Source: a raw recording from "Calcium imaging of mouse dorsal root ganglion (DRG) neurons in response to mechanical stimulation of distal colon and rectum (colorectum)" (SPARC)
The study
The authors remove mouse colorectum with its spinal nerves and attached T12 to S1 DRGs, keep them alive in warm Krebs solution, and image ganglia while stimulating the colorectum mechanically (distension, mucosal shear) and then chemically. The aim is to characterise the chemosensitivity of colorectal afferents and locate them in the DRGs.

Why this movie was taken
It is one of many recordings across mice, ganglia and stimuli, not chosen for what it shows. T12 ganglion, female, 18.5 weeks, zymosan group (treatment not detailed). The file name indicates fluid flow along the colorectal lining; onset times are not recorded. VGLUT2 sensory neurons express GCaMP6f (brighter when calcium rises); only a small share of a ganglion's neurons serve the colon. Widefield, 175 frames over 0 to 34.8 s, one in 12 of 2100 kept, so brief events can be missed. Scale not recorded. Top: fluorescence as deposited, reduced in size. Bottom: same field, aligned, each spot's rise over baseline relative to its surroundings (black none, white 4%), lightly smoothed in space and time. It hides field-wide changes; focus shifts, movement or debris can light it up, and rings or crescents are probably dust.

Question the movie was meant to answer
Do any neurons in this ganglion change calcium during mucosal shear, and if so, where and when?

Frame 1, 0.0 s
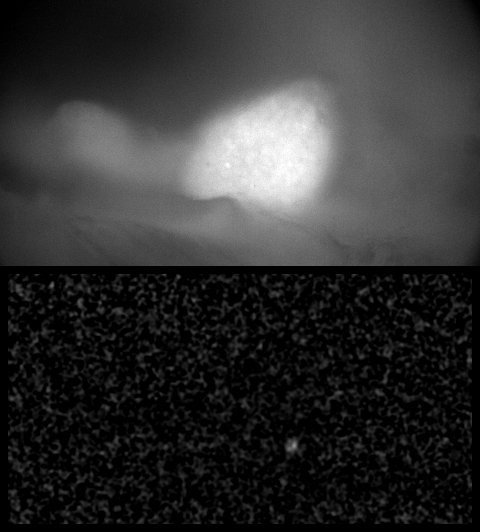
The ganglion holds the cell bodies of sensory neurons whose axons split, one branch running out to a peripheral organ and the other into the spinal cord. In colorectal afferents, shear on the mucosa can open mechanically gated channels at the endings. The resulting spikes travel along the spinal nerve and invade the soma, where voltage-gated calcium channels let calcium in and GCaMP6f brightens. The recording therefore asks which cell bodies are reached by spikes when fluid flows along the lining. T12 lies at the rostral end of the supply examined here and most of its neurons serve other targets, so few responders, or none, would be expected.

At the start, the ganglion is the bright, finely mottled body, with VGLUT2 somata packed together and overlapping out of focus. Its glow is mostly resting indicator fluorescence, and the few brightest somata show no matching rise, so they probably hold more indicator or more resting calcium. Nearly all the ganglion is quiet relative to baseline. The exception is one compact, roughly soma-sized spot inside its lower margin, already modestly raised. This is probably a neuron with elevated calcium, either firing spontaneously or recovering from earlier activity, though a small focus shift could mimic it. With flow onset unknown, it cannot yet be tied to shear.

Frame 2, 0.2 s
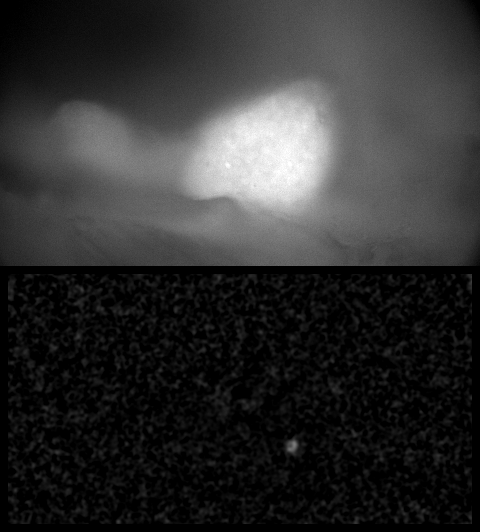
The ganglion has not visibly changed over these 0.2 s. The one raised spot near its lower margin keeps its place and roughly its brightness, and no second soma has joined it. Random noise would not stay so compact in one position while the surrounding speckle rearranges, so the spot is a real local difference from baseline, although smoothing in time makes the two frames partly dependent.

If it is a neuron, its calcium is being held up or is falling too slowly to see here. In DRG somata, GCaMP6f signals from single spikes usually return to baseline within 1 to 2 s [PMC6513768], so 0.2 s of persistence cannot separate ongoing firing from recovery, but a signal lasting several seconds would favour continued firing. The spot now looks slightly hollow, with a dimmer centre. That could be cytoplasmic GCaMP6f around a nucleus that largely excludes it, but dust or a slight shift in focus could give the same outline. A later decay or renewed rise in place would favour a neuron.

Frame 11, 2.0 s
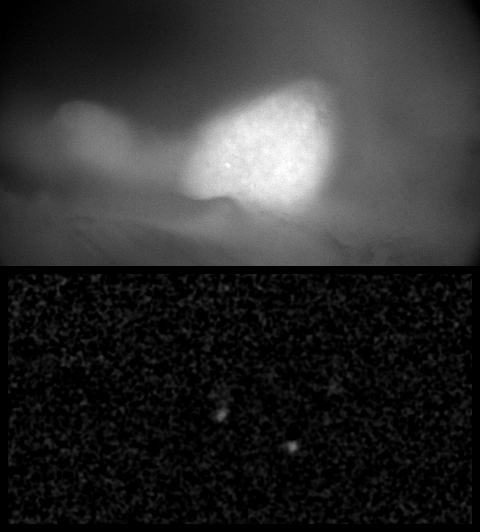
A second neuron has probably just been invaded by spikes. Between 0.4 and 0.8 s a compact, roughly soma-sized spot rises on the opposite side of the ganglion from the first. It strengthens until about 1.4 s and is still raised at 2.0 s. A fast rise followed by a hold fits a short burst letting calcium in through voltage-gated channels, with clearance slower than entry or firing continuing. The first soma stays raised without a matching step, so the two are not simply rising together, which argues against a shift of the whole ganglion.

Local motion is not excluded: a faint haze lay just beside the new spot before it rose, and a weak patch near the far margin is too dim to call a cell. The first spot now looks filled rather than hollow, which weakens the earlier suggestion of a dark nucleus. Mucosal shear could have driven the new response, but without a flow onset time, spontaneous firing is equally possible.

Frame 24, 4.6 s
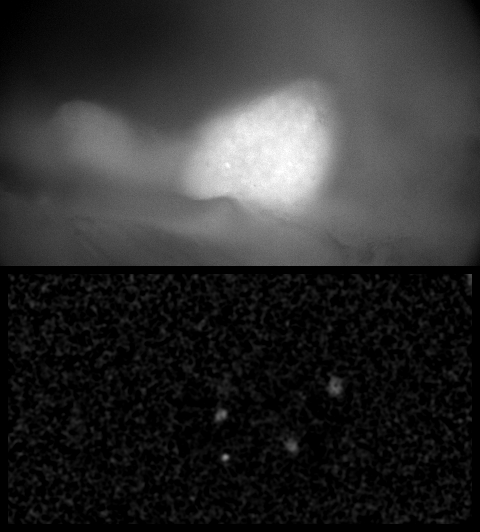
More cell bodies have probably been reached by spikes, each on its own schedule. The weak patch at the far margin, earlier too dim to call a cell, strengthens gradually, is clear by 3.2 s and is now a ring, somewhat broader than the other spots. Its slow climb would fit calcium accumulating over repeated spikes, and the ring fits GCaMP6f around a nucleus, though its place at the ganglion's edge leaves dust or an out-of-focus source possible.

A smaller spot near the notch in the lower margin appears abruptly between 3.2 and 3.8 s and then holds. It could be a small neuron after a burst, but its size and edge position also allow debris.

The second soma stays raised, while the first looks somewhat dimmer and more diffuse, perhaps starting to clear calcium. Right beside the first, another soma-sized spot rises from 2.0 s, matches the first in strength at 2.6 s and fades over about 2 s. A short burst could do this, although a dark patch lay next to it just before, so passing debris or a local change in the surroundings is also possible. The ganglion itself stays still, and the staggered onsets argue against one shared movement, but neither can separate shear responses with different thresholds from spontaneous firing.

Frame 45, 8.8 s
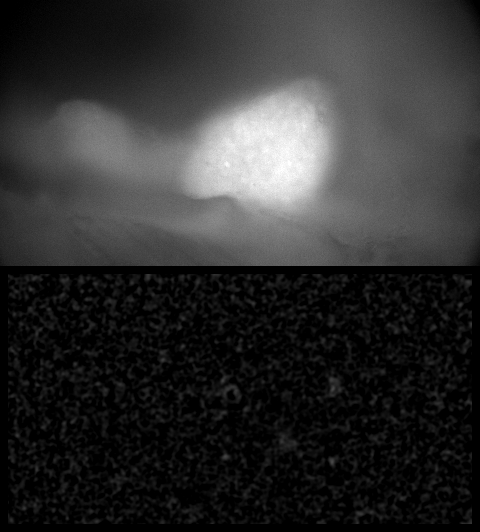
The ganglion is tugged sideways in this interval, which is the first sign that something mechanical has reached the tissue. Between 5.2 and 5.4 s it jumps by less than 1% of its width, with a smaller jump in the tissue in front of it, and it stays displaced to 8.8 s. Flow starting in the colorectum could pull on the attached nerves in this way, but handling or a colonic contraction could do the same.

The raised cells are mostly returning toward baseline, which suggests that their spiking has stopped or slowed and that pumps and intracellular stores are clearing calcium. The second soma dims from about 6.0 s and is lost in the noise by 8.8 s. The spot near the notch climbs from about 5 s to a peak near 5.8 s, then is nearly gone by 8.8 s. That is transient-like, but its climb overlaps the jump and it lies at the edge, where movement acts most. The far-margin spot weakens slowly and loses its ring, while the first stays faint and diffuse.

The notch spot fades while the displacement is steady, so movement alone does not explain that loss. Near the upper margin, a haze that appears with the jump becomes a weak ring by 8.8 s, more likely movement or dust than a soma. A speck seen beyond the lower far margin from 8.0 s drifts and is probably debris. No soma clearly switches on with the jump, so a prompt neuronal response to it is not seen.

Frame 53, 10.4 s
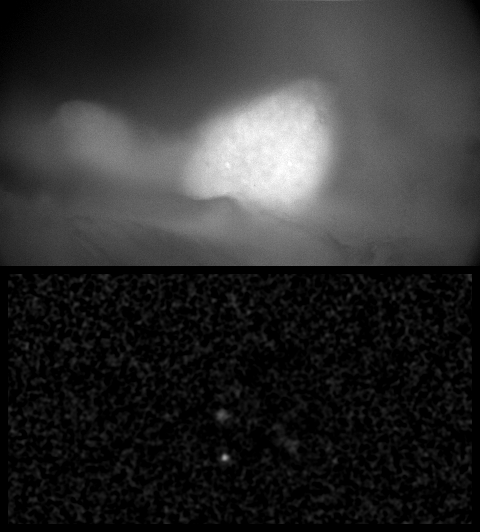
Calcium is probably rising again in two cell bodies on the notch side of the ganglion, both of which had been active before. The ganglion settles back to its original position between 9.0 and 9.4 s, ending a displacement of about 4 s. The small spot near the notch, almost gone at 8.8 s, brightens again from about 9.0 s and is the clearest signal by 10.4 s. A second rise in the same place fits a neuron firing another burst and weakens the debris reading, although its start coincides with the settling of the tissue.

Above it, inside the ganglion, the second soma rises again from about 9.6 s and is broad and bright by 10.0 to 10.4 s, at the same place as its first response. A rise, decay and renewed rise in one fixed soma strengthens its reading as a neuron, here admitting calcium during a new burst. Because it rises after the ganglion has settled, movement explains it less well.

The weak ring near the upper margin disappears as the ganglion settles, which marks it as an effect of the displacement rather than a soma. A compact weak spot remains at its inner edge, peaks at 9.4 to 9.6 s and then fades, too weak to assign. The far-margin spot is nearly lost, while the first soma stays faint and diffuse.

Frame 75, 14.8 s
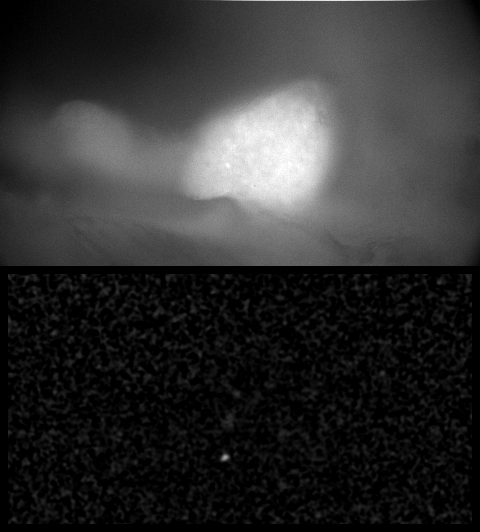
The notch-side cell appears to be the only sustained responder left, and its calcium rises and falls in repeated waves. It keeps climbing after 10.4 s, peaks around 11.2 to 11.8 s, and is much dimmer by 14.0 s, as expected if spiking slows and calcium is cleared. By 14.8 s it has partly recovered, which a fresh burst could explain. The ganglion barely moves in these seconds, so repeated edge movement is now a poor explanation. Repeated bursts in one place with no return to silence would suit a tonically driven or spontaneously bursting neuron, although the spot is small and lies at the margin.

The second soma declines from about 11 s and is nearly lost by 12.0 s, as if a short burst has ended. A faint patch about one soma width away, deeper and nearer the notch, then stays weakly raised and is probably a separate source, perhaps out of focus. The first soma sinks into the noise.

Deeper in the ganglion, two compact spots each brighten for about a second, one at 12.8 s and one toward the far side at 13.6 s. In these neurons even single spikes give GCaMP6f transients of about this duration [PMC6513768], so they could be one or a few spikes, but each is seen only once. A weak spot in the upper part stays slightly raised throughout. This shows no broad recruitment that would point to shear.

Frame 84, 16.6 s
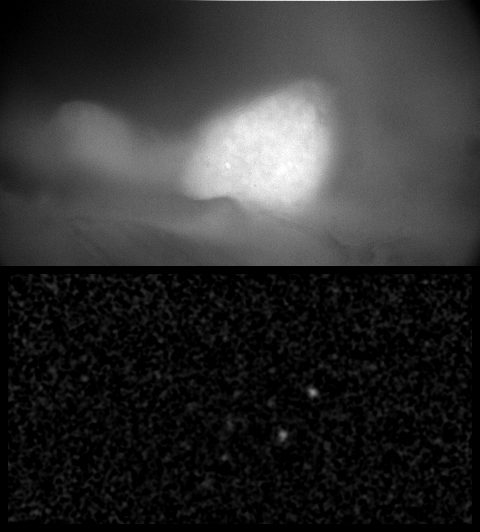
Two cell bodies in the far half of the ganglion have probably just been reached by spikes, close together in time. Both start to rise at about 14.6 to 15.0 s, pause half-raised from about 15.0 to 15.6 s, and climb again to be strong by 16.4 to 16.6 s. One is compact and lies near the far margin. The other is broader, deeper toward the lower margin, and sharpens from a diffuse patch. It occupies the place of the spot that flared beside the first soma at 2.6 s, so it may be the same neuron firing again. A two-step climb would fit a few spikes and then a burst admitting more calcium.

Their near-synchrony is the best hint so far of a common input, such as shear reaching the endings of two colorectal afferents, but it also fits chance spontaneous firing. The ganglion does not measurably move as they rise, so a shared movement is unlikely.

Meanwhile the notch-side cell dims and is barely visible by 16.6 s. Its fall during the paired rise argues against uniform brightening. If the earlier jump of the tissue marked the start of flow, these cells follow it by about 10 s, which would be slow for a direct mechanical response. Most somata remain quiet.

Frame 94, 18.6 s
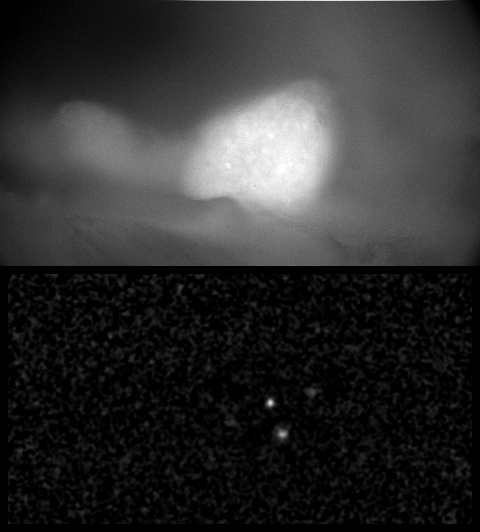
A third cell body, in the middle of the ganglion between the previous pair, has probably been invaded by a burst of spikes. Only a faint trace at 16.6 s, it is clear by 17.0 s, strengthens until about 17.8 s and then holds as the strongest signal. A small bright point is now also visible at that place in the fluorescence itself, so this is the best-supported neuronal response so far. Its rise over about a second followed by a plateau fits continued firing that balances calcium clearance.

The earlier pair now separates. The far-margin cell falls to about half and becomes a weak, broad patch by 18.6 s, as if its spiking is slowing, while the deeper cell keeps climbing and is about a third brighter than at 16.6 s. It also gains a soft halo, probably light scattered by overlying tissue. This divergence weakens a shared movement. Three onsets within about 3 s could reflect shear reaching afferents with different thresholds and adaptation, but chance spontaneous firing remains possible. The notch-side cell is now lost in the noise.

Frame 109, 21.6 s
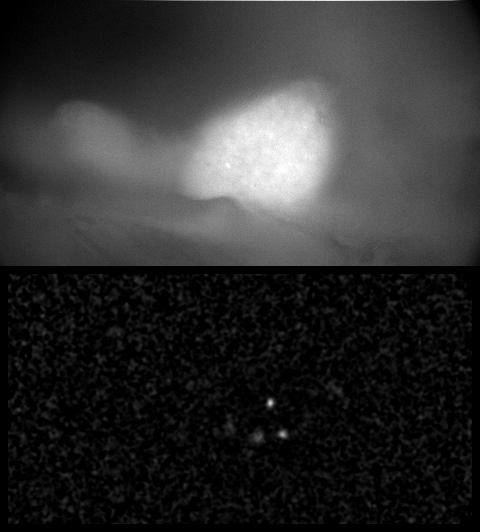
Two cell bodies are probably still being driven by repeated spikes. The mid-ganglion neuron has held its calcium near its plateau for about 4 s. GCaMP6f in DRG somata usually returns to baseline within 1 to 2 s of single spikes [PMC6513768], so slow clearance alone is unlikely to hold it up, and entry must be roughly matching clearance, as in a slowly adapting or tonically firing afferent. The deeper cell climbs to its own peak at about 19.4 s, falls by about a third by 20.6 s, and partly recovers by 21.6 s, as if its firing rate rises and falls. Its halo is lost. Scattered light should track its source, so part of the halo may instead have come from an out-of-focus neighbour. The far-margin cell briefly recovers at 19.0 to 19.2 s, then sinks into the noise by about 20.2 s, consistent with its spiking having stopped.

A new, roughly soma-sized patch appears beside the deeper cell, on its notch side, from about 20.8 s and strengthens by 21.6 s. It may be another neuron beginning to fire, but it is still diffuse. Prolonged responses in a few cells could suit sustained shear, but do not establish it.

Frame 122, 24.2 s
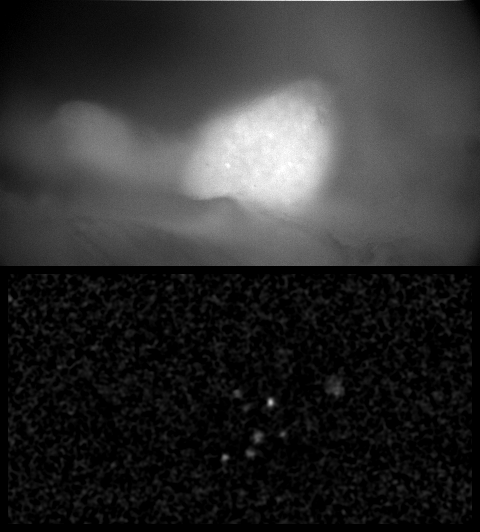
More cell bodies are probably being reached by spikes while an earlier responder recovers. The mid-ganglion neuron holds its plateau, now for over 6 s, as if continued firing balances clearance. The deeper cell fades to a faint trace, consistent with its spiking slowing. Its notch-side neighbour, diffuse when it appeared, strengthens to about 23.4 s and then stays raised, which supports its reading as a separate neuron. A soma-sized spot just below that neighbour is clear by 23.8 s and may be another.

Two earlier sources return in their original places. The broad patch at the upper far margin, active in the first 10 s and then silent, rises again from 21.6 s and is clear by 22.0 s. Repetition at a fixed place favours a neuron, probably deep or out of focus. The spot beside the notch returns by 22.8 s, dips by nearly half at 23.6 to 23.8 s and is brighter again at 24.2 s, as separate brief bursts would do. The ganglion barely moves in these seconds, so movement explains neither well. Two faint notch-side spots above remain unassigned.

The opposite trends in neighbouring cells also argue against one shared movement. More active cells would suit shear, but spontaneous firing remains possible.

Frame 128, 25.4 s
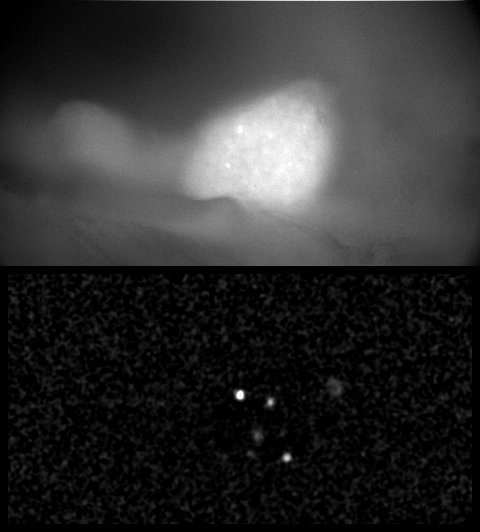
A neuron in the upper notch-side part of the ganglion has almost certainly just been invaded by a strong burst of spikes. It lies at, or just beside, one of the two faint, unassigned spots: that place is weakly raised at 24.6 s, brightens from 24.8 s, jumps by 25.0 s and is close to the top of the display scale by 25.2 s. A bright soma now also stands out there in the GCaMP6f fluorescence itself, making this the best-supported response so far. The weak start and steep rise fit a few spikes followed by high-frequency firing that opens many voltage-gated calcium channels, unless the weak part came from an overlapping neighbour, since its centre lay slightly to one side.

A second cell near the lower margin rises from a faint trace at about 24.8 s and is strong by 25.4 s. The mid-ganglion neuron holds its plateau within about a tenth, so it is probably still firing. The deeper cell is lost, its notch-side neighbour weakens a little and the notch spot fades, so firing is probably easing there while calcium clears. These different courses argue against shared movement. Two onsets within half a second could reflect shear on both endings, but coincident spontaneous firing is not excluded.

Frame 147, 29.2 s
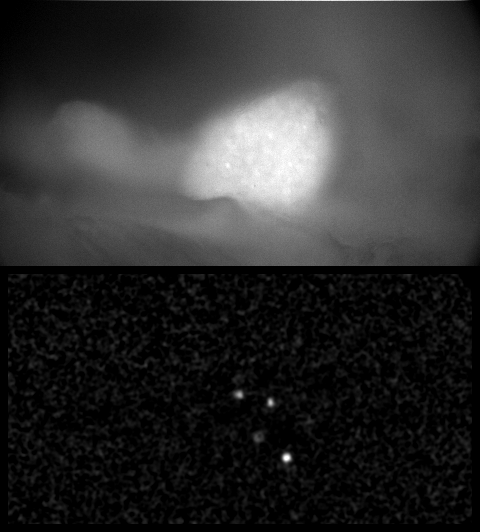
The two recently recruited neurons now diverge, probably because one fires in separate bursts while the other keeps going. The upper notch-side neuron eases at 26.0 to 26.4 s, then grows to its largest and brightest at 27.2 s, as if a second burst let in calcium before the first had cleared. It is still strong at 28.0 s but falls to under half by 29.0 s, over about the 1 to 2 s that GCaMP6f needs to recover in DRG somata [PMC6513768], and is already rising again at 29.2 s. This rise and fall in a discrete soma is hard to explain by dust or drift. A faint patch also appears just above it, toward the upper margin, from about 28.6 s.

The lower-margin neuron climbs until about 26.2 s and holds for about 3 s, longer than slow clearance should explain, which suggests sustained spiking. The mid-ganglion neuron, which lies beside the upper one toward the far side, also holds, now 12 s after it rose. Below them, the notch-side neighbour of the deeper cell persists more weakly and looks like a ring at 29.2 s, perhaps cytoplasm around a nucleus but equally an out-of-focus source. The upper far-margin patch fades by about 28.4 s.

Rapidly and slowly adapting afferents could respond to shear this way, but so could independent spontaneous firing.

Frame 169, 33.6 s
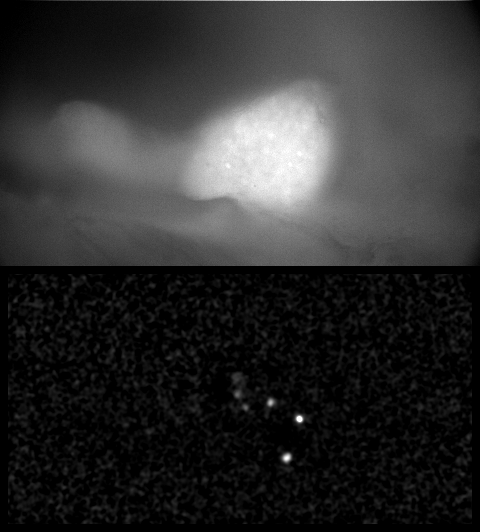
Another neuron in the far half of the ganglion has very probably just been invaded by a strong burst of spikes. Its soma is only faintly raised at 31.4 s, climbs steeply to 32.2 s, is near the top of the display scale by 32.6 s and holds to 33.6 s, when it also stands out in the GCaMP6f fluorescence. It is not the mid-ganglion neuron, which lies more than a soma width away and still holds its own plateau, about 16 s after it rose. It sits where a compact spot flared for about a second at 13.6 s, so the same neuron may have fired briefly then.

The upper notch-side neuron fires in separate bursts. It rebounds to a peak at 29.6 s, decays to a weak glow by 31.4 s, rises again to 32.0 s and decays once more. Each rebound clears within about 2 s and the ganglion does not move with it, so these are best read as fresh bursts. The lower-margin neuron has stayed high for about 8 s, dimming only slightly, which favours continued firing. The ringed patch below the mid-ganglion neuron fades into the noise. Two faint patches flanking the upper neuron strengthen by 33.6 s but remain unassigned.

This mix of sustained and intermittent activity shows no common onset that would identify shear as its cause.

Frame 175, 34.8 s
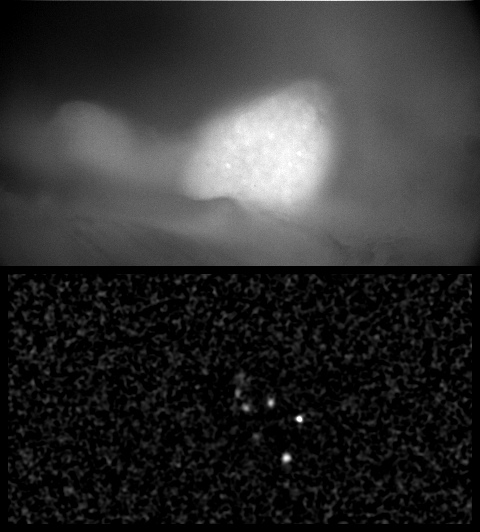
Three neurons probably keep firing as the recording ends. The far-half neuron has stayed near the top of the display scale for over 2 s, so calcium entry is probably keeping up with clearance. The lower-margin neuron has been raised for more than 9 s, and the mid-ganglion neuron has held its plateau for about 17 s. Both far exceed the recovery time of GCaMP6f after single spikes, so firing has probably been continuous.

The upper notch-side neuron is down to a weak glow without a further burst, while the patch just below it, climbing since about 31 s, steepens after 34.0 s and becomes soma-sized. It is probably another neuron starting to fire, since the ganglion does not move measurably as it brightens. A fainter patch reappears where the deeper cell's notch-side neighbour had been, but stays unassigned because noise is higher in the last frame.

Overall, a few somata in this ganglion very probably changed calcium, most convincingly from about 17 s, 25 s and 32 s. Without flow timing, their staggered onsets cannot separate shear-evoked from spontaneous firing, nor identify the cells as colorectal afferents.

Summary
Colorectal afferents have their cell bodies in the DRG. Mechanical force at their endings can trigger spikes that invade the soma, open voltage-gated calcium channels and brighten GCaMP6f. In this T12 ganglion most VGLUT2 somata stayed near baseline. Until about 14 s only weak, scattered spots rose and faded, though some repeated in place. The ganglion jumped at 5.4 s and settled back at 9.0 to 9.4 s, and some early spots may partly reflect that movement. Two far-half cells began to rise together at about 14.8 s. A mid-ganglion neuron followed at about 17 s and held its plateau to the end. At 25.0 s an upper notch-side neuron rose steeply, surged again near 27 s, fell by 29.0 s and rebounded at 29.6 and 32.0 s. A lower-margin neuron rose at about 25 s and stayed high. A separate far-half neuron rose at about 32 s and remained bright at 34.8 s. The cells therefore probably fired on separate schedules, some in bursts and some continuously.

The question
The movie answers this partly. A few neurons very probably changed calcium. The strongest cases are the mid-ganglion cell from 17.0 s, the upper notch-side cell from 25.0 s and the far-half cell from about 32 s, because each also stood out in the fluorescence itself. The lower-margin cell from 25 s is well supported by its fixed place and long plateau. The frames at 25.4 and 34.8 s show these responses best, while those at 0.0 and 8.8 s show how weak the early signals were. Whether shear caused any of this is not answered. Flow onset is not recorded, the rises are staggered, and nothing identifies the cells as colorectal afferents. Few would be expected here, since tracing from the mouse distal colon labels only scattered cells in T12 [PMC11263295].

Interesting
1. The tissue may have recorded the stimulus. The ganglion's jump at 5.4 s resembles the stepwise shifts in a distension recording of this ganglion, and tissue in a shear recording of the L1 ganglion also starts to move near 5.4 s. If flow began then, the clear responses lag it by about 9 s or more, which weakens a direct response to onset. The jump is certain, its cause a guess. Logged flow onset and no-flow controls would test it.

2. The upper neuron rose and fell within seconds while the mid-ganglion neuron stayed high for about 17 s. GCaMP6f in DRG somata usually recovers within 1 to 2 s of single spikes [PMC6513768], so the long plateaus suggest continued firing rather than slow clearance. They could be rapidly and slowly adapting afferents, or cells firing spontaneously. Recording spikes from their axons during graded shear would separate these.

3. The responders only partly repeat between recordings of this ganglion. In a shear recording from another layer, a cell at or beside the upper neuron's place rises at about 24 s, close to its time here. In another shear recording the four strongest cells stay near baseline or respond weakly, and the two far-half cells of 14.8 s also brighten during distension. That mixture fits some driven afferents among spontaneous firing, but confidence is low because focus may differ. Interleaved repeats with and without flow, and retrograde labelling from the colon, would test it.

